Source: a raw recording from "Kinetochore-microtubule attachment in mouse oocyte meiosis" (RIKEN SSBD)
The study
The authors ask how the stability of attachments between kinetochores (the sites on chromosomes that bind spindle microtubules) and microtubules is regulated during meiosis I, looking at kinases and at the phosphatase PP2A.

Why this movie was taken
It is one of a set of similar recordings of oocytes expressing different PP2A regulatory subunits (B55, B56 or PR72), apparently made to compare where each subunit is located. Here one mouse oocyte expresses B55 (identified by folder and file name) fused to three mEGFPs (green) and H2B-mCherry (chromosomes, magenta). No drug or other treatment is recorded. Left: confocal fluorescence, maximum projection of 17 planes 1.5 µm apart, so depth is lost. Right: transmitted light, middle plane only. Field 30 µm, 0.068 µm per pixel; 57 frames, about 15 min apart, 0 to 839.2 min; no clock is printed. The stage at the first frame is not recorded. Three frames are black (missing). Whole-field jumps are probably microscope re-centring. Images are smoothed, gamma 0.8, with fixed contrast per channel, so a weak channel may show mostly background; bleaching is uncorrected. The recording was not selected and may be uneventful.

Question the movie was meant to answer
Where is the B55 fusion over time relative to the chromosomes, and does its distribution change?

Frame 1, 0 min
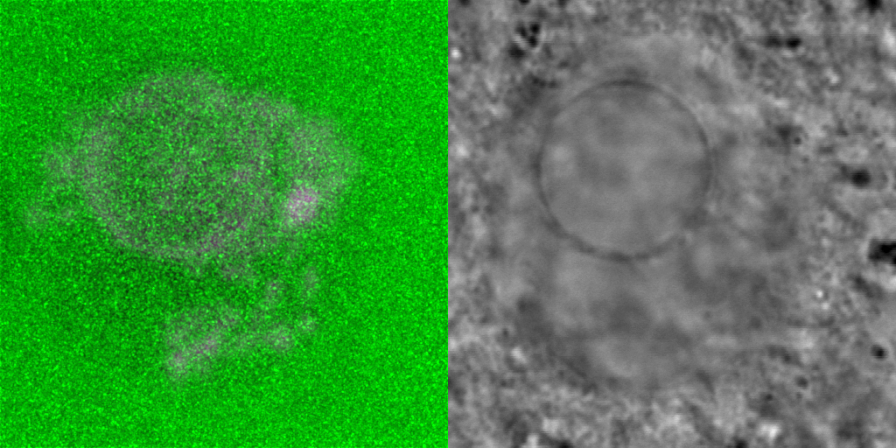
This is a fully grown mouse oocyte still arrested in prophase I, with its nucleus, the germinal vesicle, intact. In transmitted light the nucleus is the smooth, granule-free region, a little over 20 µm across, set in granular cytoplasm. The sharp circle inside it, about 11–12 µm wide, is the large nucleolus, not the nuclear envelope. H2B-mCherry shows chromatin spread over and around the nucleolus, with a compact clump at its side, probably clustered pericentromeric heterochromatin, and looser strands beyond. No condensed bivalents are present yet.

Normally, Cdk1 activation dismantles the envelope, the chromosomes condense, and a spindle assembles over several hours without centrosomes. Kinetochores gain and lose microtubules until the bivalents are correctly attached; then homologues separate and one set leaves in a polar body. Kinases such as Aurora B/C destabilise attachments by phosphorylating kinetochore proteins, and phosphatases oppose them. PP2A's regulatory subunit directs where it acts: in other work, B56 binds kinetochores and centromeres.

The movie asks where B55 goes. For now B55-3mEGFP fills the cytoplasm and is dimmer over the nucleus, suggesting it is largely excluded, with no enrichment on chromatin. The projection adds cytoplasm above and below the nucleus, and the signal is noisy, so a small nuclear pool cannot be ruled out.

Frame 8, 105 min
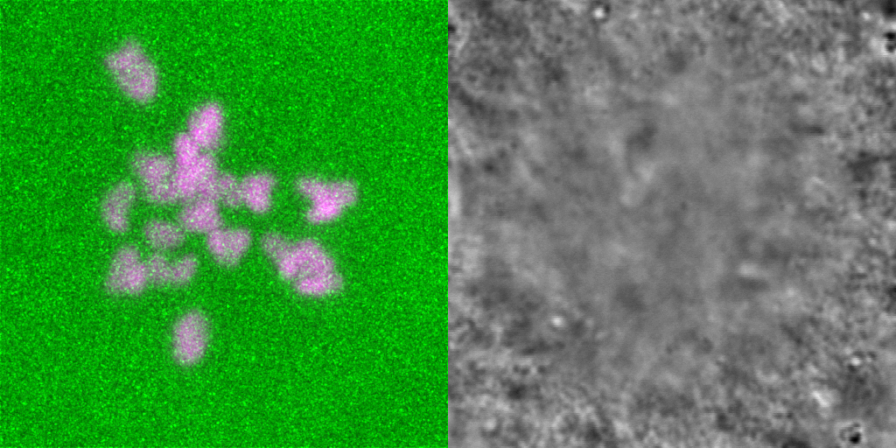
The oocyte has resumed meiosis: its germinal vesicle breaks down between 30 min, when the nucleus and nucleolus are still intact, and 75 min, when both outlines are gone. Rising Cdk1 activity probably drives this by disassembling the lamina and pores, shutting down the nucleolus and activating condensins. H2B-mCherry chromatin, only slightly more clumped up to 30 min, has become compact bodies by 75 min. The clusters then loosen, and by 105 min many separate bivalents are visible, though overlap hides the full 20. They remain scattered over about 20 µm with no plate, consistent with early prometaphase. Early microtubule growth and chromosome-based motors may be separating them, but microtubules are unlabelled. A granule-poor zone still marks the former nucleus, so organelles have not fully moved in.

B55-3mEGFP is about half as bright over the nuclear centre as in the surrounding cytoplasm at 30 min, a deeper shadow than at the start, probably because the nucleus is better centred in the imaged planes. By 75 min most of that shadow has filled in, as expected once the envelope barrier is gone. A shallow dip of roughly 12–15% remains over the former nuclear area through 105 min. There are no distinct kinetochore-like foci and no chromosome enrichment; the pale bivalents are explained by H2B overlapping the diffuse signal.

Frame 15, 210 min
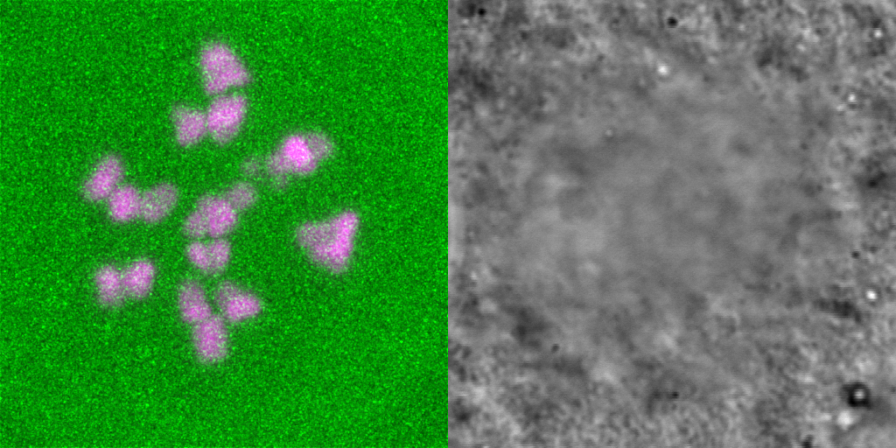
The bivalents are pulling apart from one another without aligning, so the oocyte remains in prometaphase I. A crowded central group persists to about 150 min, then opens up by 180–195 min. By 210 min, compact bodies with clear gaps occupy much the same roughly 20 µm territory, so the array has mainly thinned at its centre rather than expanded. Several bodies look two-lobed, but projection cannot tell one bivalent from two overlapping ones.

In other mouse oocyte studies, chromosome arms and motors push bivalents outward over a growing ball of microtubules before it becomes bipolar. That probably explains this dispersal, although the microtubules are unlabelled. The smooth, granule-poor zone persists around the chromosomes and may house the forming spindle.

B55-3mEGFP stays diffuse, with no kinetochore-like foci or chromosome enrichment. Its slight dimming extends well away from the chromosomes, so bleaching is a simpler explanation than relocation. Attachment status cannot be judged here.

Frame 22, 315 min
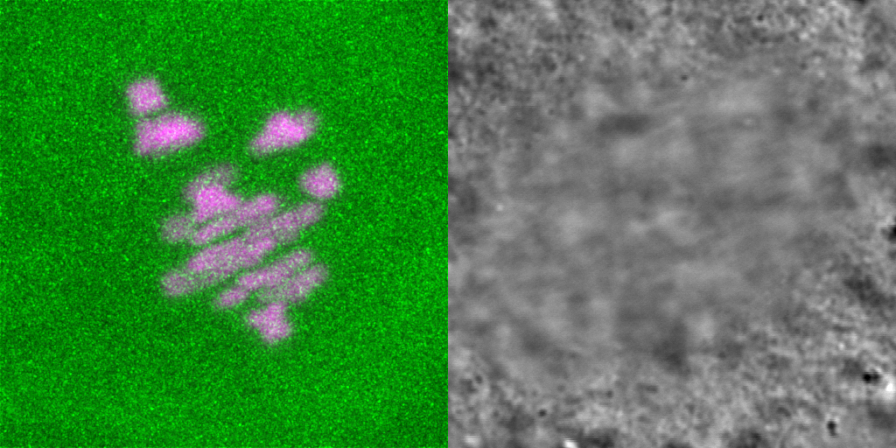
The bivalents have come under a shared, two-sided pull, which suggests the spindle has become bipolar. At 225 min they are still mostly compact and scattered. By 270 min several are elongated with a similar tilt, and through 285–300 min more become stretched, though some remain spread along that axis. By 315 min most lie side by side as parallel rods, several about 5–6 µm long, gathered into a loose plate. An outlying body toward one pole at 300 min is no longer separate, so it has probably congressed. A few bivalents remain outside the main group, so this is late prometaphase.

Homologous kinetochores pulled toward opposite poles, while chiasmata hold the homologues together, would explain the stretching. Faint striations in the granule-poor zone roughly follow the same axis, probably reflecting the spindle. Stretch implies load-bearing attachments, but not that every attachment is correct.

B55-3mEGFP remains diffuse, with no visible kinetochore or spindle enrichment as tension appears.

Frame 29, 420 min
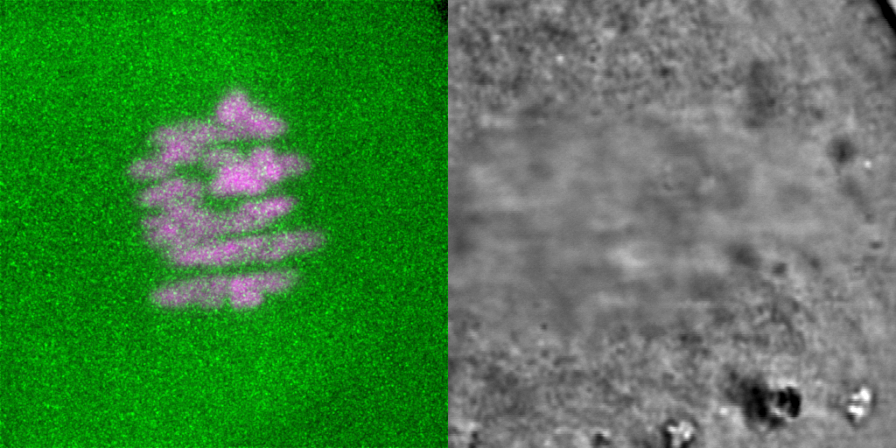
The bivalents have congressed into a metaphase I-like plate and stay stretched along the spindle axis. By 330–345 min the stragglers at one end have drawn into a tilted band, which is tightest along the axis at 345 min, about 11 µm. By 360–375 min the bivalents reach farther along the axis again, about 13–14 µm, and they hold close to that through 405 min, so kinetochore pulling has probably settled near a steady balance, though spindle rotation in projection could contribute. Between 405 and 420 min the plate shortens across the spindle, from about 17–18 to 15 µm, while its extent along the axis does not grow (about 12–13 µm). The bivalents are therefore packing more evenly into the plate; neither a rise in stretch nor a start of homologue separation is shown.

Axis-parallel striations, clearest at 390 min, support a bipolar spindle. The oocyte edge enters view by 405–420 min, so the spindle is probably migrating toward the cortex, although re-centring hides its actual path.

B55-3mEGFP stays diffuse, without kinetochore foci. Its dimming toward the cortex probably reflects thinner cytoplasm within the projection.

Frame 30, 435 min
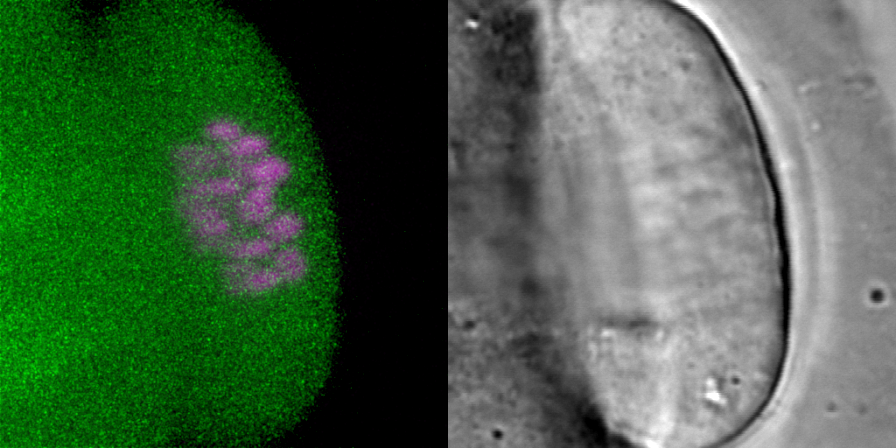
The oocyte has probably entered anaphase I and begun extruding its first polar body within this single 15 min interval. At 420 min stretched bivalents spanned about 12–13 µm along the spindle; now the chromosomes form short, compact bodies grouped within about 8 µm of that axis, near the cortex, and cover less than half the earlier chromatin area. This fits one set of separated homologues, with the brighter ends leading toward the cortex as probable centromeric ends and dimmer arms trailing. The sister set is not visible and probably lies deeper, outside the field, so separation is inferred. Because bivalents were no longer along the axis at 420 min than in the previous hour, anaphase probably began after that frame.

The cortex now forms a broad lobe around this set, and indentations at its base suggest an actomyosin furrow. Anaphase-promoting complex activity, releasing separase and lowering Cdk1, would normally drive both changes; in other mouse oocytes Cdk1 inactivation triggers anaphase and, at the same time, actin polymerisation that pushes the spindle into the cortex (PMC6168559).

B55-3mEGFP fills the lobe without enriching on chromosomes or at the furrow. B55 promotes M-phase exit in other cells, but its activity is not reported here.

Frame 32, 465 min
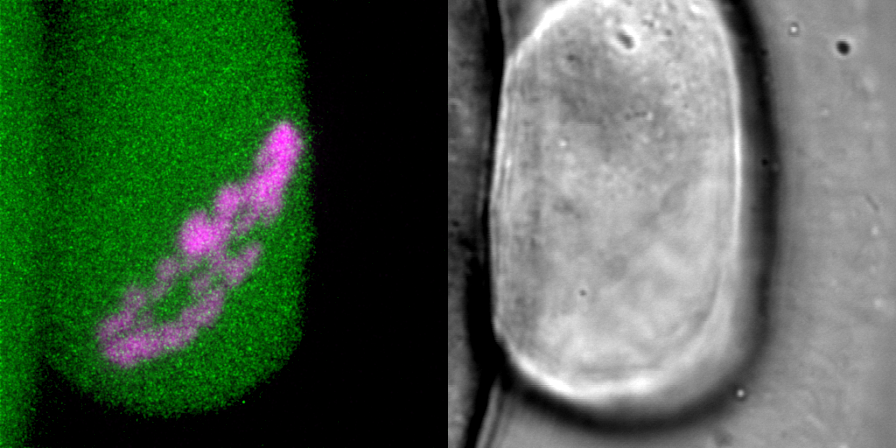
The oocyte has carried one chromosome set to the far cortex of its polar body and has largely cut that cell off. By 450 min the set lies flush beneath the outer membrane as a band about 15 µm long and under 2 µm thick, as expected when anaphase draws homologues to the pole. This strengthens the anaphase reading of 435 min, although the partner set remains outside the field.

By 465 min a sharp boundary runs between the polar body and oocyte, so the furrow has ingressed, probably through actomyosin constriction. Whether a thin midbody bridge remains cannot be seen. The chromosome sheet has tilted across the polar body: one end stays at the outer membrane while the rest has swung off it, revealing an open, ring-like part. Perhaps the chromosomes encircled the spindle pole, and loss of spindle anchorage or turning of the polar body exposed the ring.

B55-3mEGFP is shared into the polar body and remains diffuse, without enrichment on chromosomes or at the new boundary, where signal dips as the cells separate.

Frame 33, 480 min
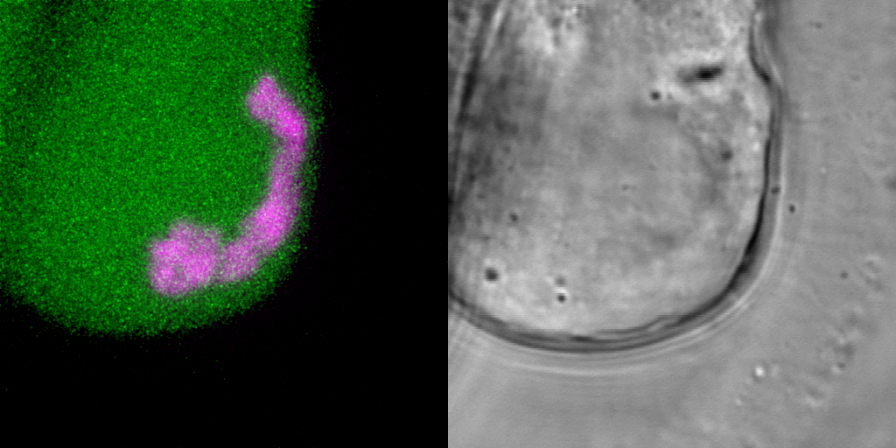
The chromosome set is still condensed inside the polar body, but it has folded into a different arrangement. At 465 min it was a tilted sheet with an open, ring-like end. Now a curved band about 2 µm thick follows the cortex and ends in a clump about 4–5 µm across. Individual chromosomes are harder to tell apart, so they have probably drawn closer together, as expected after anaphase when spindle forces fall away. Turning of the polar body could also show the same sheet edge-on and hide the ring, and it would explain the changed outline.

The polar body now fills almost the whole view, so its border with the oocyte lies obliquely near the edge of the field. B55-3mEGFP still dips there, to about 60% of its level inside the polar body, much as at 465 min. The furrow therefore shows no sign of relaxing; whether abscission is complete cannot be seen.

B55-3mEGFP stays diffuse through the cytoplasm, with no enrichment on the clustered chromosomes and no sign of exclusion by a re-forming nuclear envelope.

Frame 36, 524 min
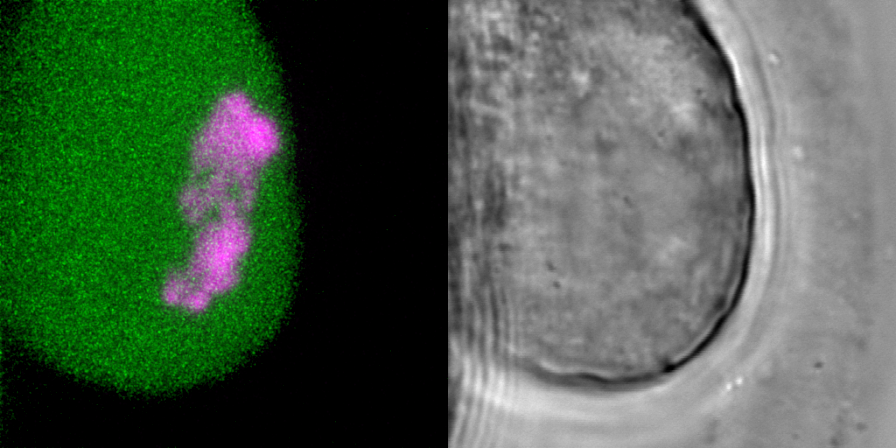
The polar body's chromosomes stay condensed in one connected mass and pivot partly away from the cortex. The 480 min band hugging the membrane gives way by 495 min to two dense ends joined by dimmer strands with gaps. By 524 min the mass is still about 15 µm long; its lower end lies about 5 µm from the nearest membrane, but its upper end still sits within about 1 µm of the side cortex. This looks like a ring or curved sheet seen obliquely, which favours turning over the tighter clustering suggested at 480 min. Loss of spindle anchorage probably frees one end while the other may remain held near the cortex.

The lateral boundary with the oocyte, with a notch at its base, is clearly in view at 495–510 min, so the polar body remains well demarcated; abscission still cannot be confirmed.

Oocytes normally pass from meiosis I to II without an interphase, as Cdk1 activity recovers. The lack of decondensation fits, but the oocyte's own set remains unseen. B55-3mEGFP stays diffuse, with neither chromosome enrichment nor nuclear exclusion.

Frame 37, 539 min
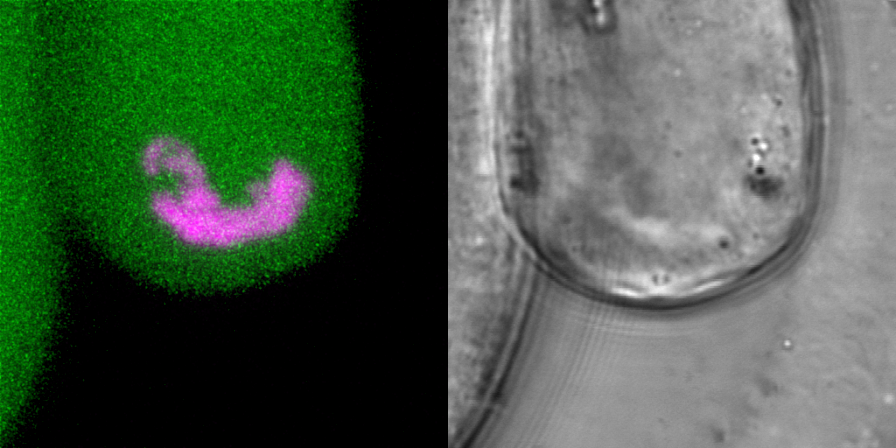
The polar body now stands out as a separate, blunt-ended cell lying alongside the oocyte. It is about 20 µm wide, with a membrane running up its flank and a cleft at its base where the two cells diverge. The furrow has clearly partitioned the cytoplasm over the visible length, but any remaining midbody bridge would lie outside this view, so abscission is still unproven.

The polar body's chromosomes have changed from a gapped, 15 µm mass along its side to a more continuous arc about 11 µm across, 3 µm from its blunt end. A thin hook remains at one end. Because the cell outline changes too, the polar body has probably turned, showing the curved sheet from another angle; some drawing together of the chromosomes is also possible. They remain condensed, with no sign of a nucleus re-forming.

B55-3mEGFP is similarly diffuse in both cells and dips along their boundary, probably where little cytoplasm lies. It shows no chromosome enrichment.

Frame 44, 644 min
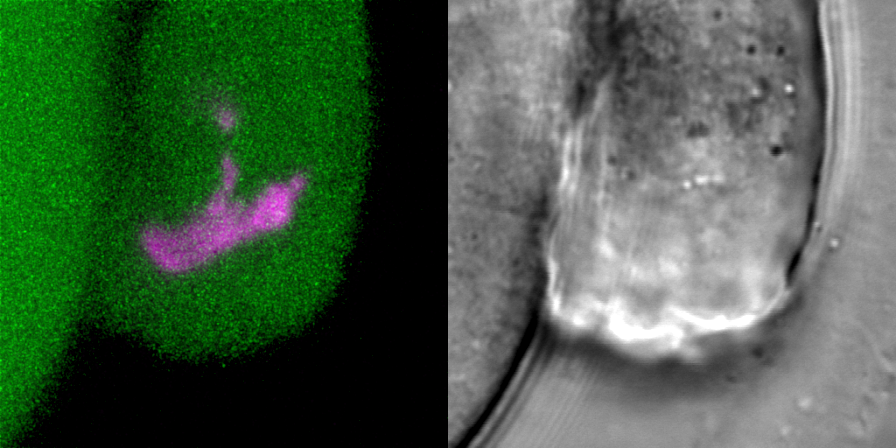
The polar body's surface is becoming unstable while its chromosomes stay condensed. Its blunt end is smooth through 569 min, first indents at 584 min, forms broad lobes by 599–614 min, and breaks into finer scallops by 629–644 min. This probably reflects uneven actomyosin contraction and blebbing or membrane folding, which can precede polar-body degeneration, but defocus exaggerates the edge and death is not shown.

The chromosomes move off the blunt end before the surface changes, from about 3 µm at 539 min to 7 µm by 569 min. The arc then flattens and tilts into a bar about 11 µm long, still roughly 6 µm away at 644 min. Its hook draws into a thin stalk, with a small piece beyond a gap from 584 min. That piece fades and returns more than once, so it is probably moving in depth, and it may still be joined by unseen chromatin. No rounded nucleus has re-formed.

B55-3mEGFP remains diffuse without chromosome enrichment, but the polar body dims gradually from about 554 min and reaches roughly two-thirds of the oocyte's level by 644 min. Thinner cytoplasm within the imaged planes could explain this; divergence after abscission is another possibility.

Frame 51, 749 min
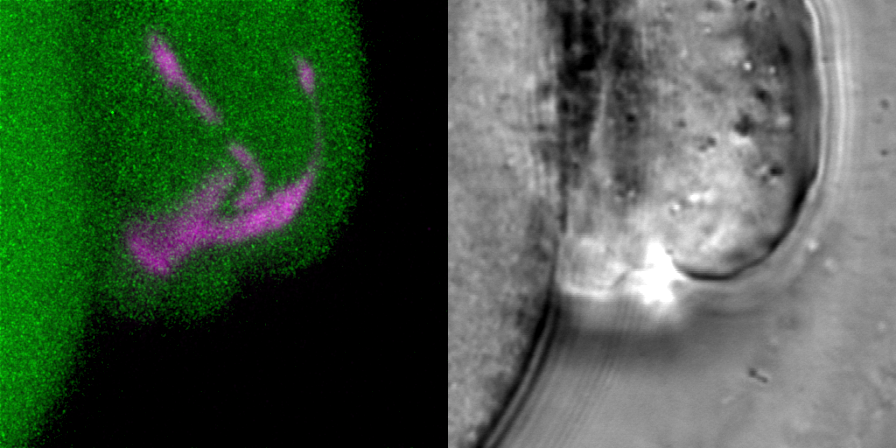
The polar body's condensed chromatin is being drawn out into strands instead of gathering into a nucleus. The small piece beyond the stalk grows between 659 and 689 min into a rod, about 7 µm long by 749 min and still separated from the stalk by a gap. From 674 min the bar's outer end also extrudes an arm, which thins by 734 min to a thread ending in a bead, about 8 µm away beside the outer membrane. A slit opens within the bar from 719 min. The thinning thread suggests stretching, perhaps by residual microtubules or actin flow, although rotation of a folded sheet could reveal part of this.

The blunt end draws in, and its scallops give way to two lobes with a cleft between them by 734–749 min. Uneven cortical contraction probably drives this; there is no fragmentation, so the degeneration suggested earlier remains unproven.

B55-3mEGFP stays diffuse, dimmer in the polar body than in the oocyte, without following the extending chromatin.

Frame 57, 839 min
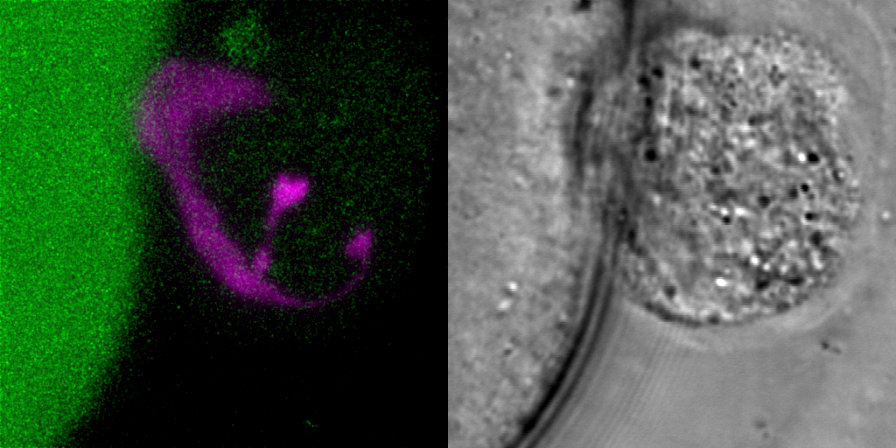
The polar body has died by losing membrane integrity, abruptly, between 794 and 809 min. At 794 min its cytoplasm still holds B55-3mEGFP. By 809 min about four-fifths of the fusion is gone, and slightly more by 824–839 min, while organelles stand out as coarse granules in a rounded ghost, as expected when soluble protein escapes through a ruptured membrane. H2B-mCherry chromatin stays behind, so bleaching or lost focus cannot explain this. A patch about 3 µm wide keeps B55, probably a sealed fragment. The oocyte keeps its own B55, implying its cytoplasm was already sealed off, so abscission was probably complete.

Before rupture, the rod shortens into a bead and draws back toward the bar. A thin stalk now visibly joins them, so the earlier gap was probably unresolved chromatin. After rupture the main band is broader and dimmer, perhaps swelling as ionic conditions change, or turning.

The escape suggests most polar-body B55 was soluble; no chromosome-bound pool is revealed once it clears. The oocyte's own chromosomes remain unseen.

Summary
The oocyte completes most of meiosis I. Its germinal vesicle is intact at 30 min and gone by 75 min, and separate bivalents are visible by 105 min. They disperse without aligning until about 210 min. By 315 min, parallel stretched bivalents suggest a bipolar spindle in which opposing microtubule pulls are resisted by chiasmata. A metaphase I-like plate follows, with bivalents held at a nearly constant stretch from 360 to 420 min. One chromosome set occupies a cortical lobe by 435 min, consistent with anaphase I, and the furrow has outlined a polar body by 465 min. Microtubules, kinetochores, Cdk1 activity and actomyosin are unlabelled, so their roles come from other work.

The polar body's chromatin stays condensed, changes shape and is drawn into strands. Between 794 and 809 min the polar body abruptly loses about four-fifths of its B55-3mEGFP, probably by membrane rupture. The oocyte keeps its own, but its remaining chromosomes are never seen, so entry into meiosis II is not shown.

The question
The movie answers this partly. B55-3mEGFP is mainly cytoplasmic and dimmer over the germinal vesicle (0–30 min). It becomes nearly uniform after breakdown, with a shallow dip left over the former nucleus (105 min), and shows no visible enrichment on chromosomes through dispersal, stretching and anaphase (210, 315, 420 and 435 min). It stays diffuse in the polar body (465 and 539 min), dims there to about two-thirds of the oocyte's level by 644 min, and is then lost. The clear redistributions therefore accompany loss of a nuclear barrier and of polar-body integrity. In a B56 recording from the same set, the fusion does rise above its surroundings on late chromosomes, so enrichment of that size would be detectable. One sibling B55 oocyte is brighter on both sides of a late plate, so a weak spindle pool is possible.

Cytoplasmic signal falls by about a quarter in the first 270 min, then holds level to 420 min; the oocyte is still about 30% below its starting level at 839 min. Bleaching, perhaps offset by continued synthesis, or imaging depth could explain this. Noise, projection, the bright soluble pool and the lack of a kinetochore marker could hide a weak bound fraction.

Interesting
1. The polar body seems large: at 465 min it is about 16 µm wide and extends more than 25 µm before leaving the field. Incomplete spindle migration or B55 expression could enlarge it, but flattening could mislead. In other mouse oocytes, failed spindle migration or protrusion after anaphase onset enlarges polar bodies, and some control oocytes also make large ones (PMC6168559). Confidence is low. Whole-cell volumes and spindle position could be compared with uninjected and mEGFP-only oocytes.

2. Polar-body chromatin forms beaded threads (734–839 min) instead of a rounded nucleus. Residual microtubules or actin flow might pull it, or a folded sheet might be turning. The shape change is certain; the force is not. Live tubulin, actin and lamin markers, followed by acute depolymerisation of each filament, would separate these explanations.

3. The polar body loses most of its B55 within one interval while its chromatin remains. Rupture is likely, and B55 was probably mostly soluble there; the cause is unknown and could include phototoxicity. An impermeant dye and a second soluble protein would test rupture, a lower light dose its cause, and FRAP before lysis B55 mobility.

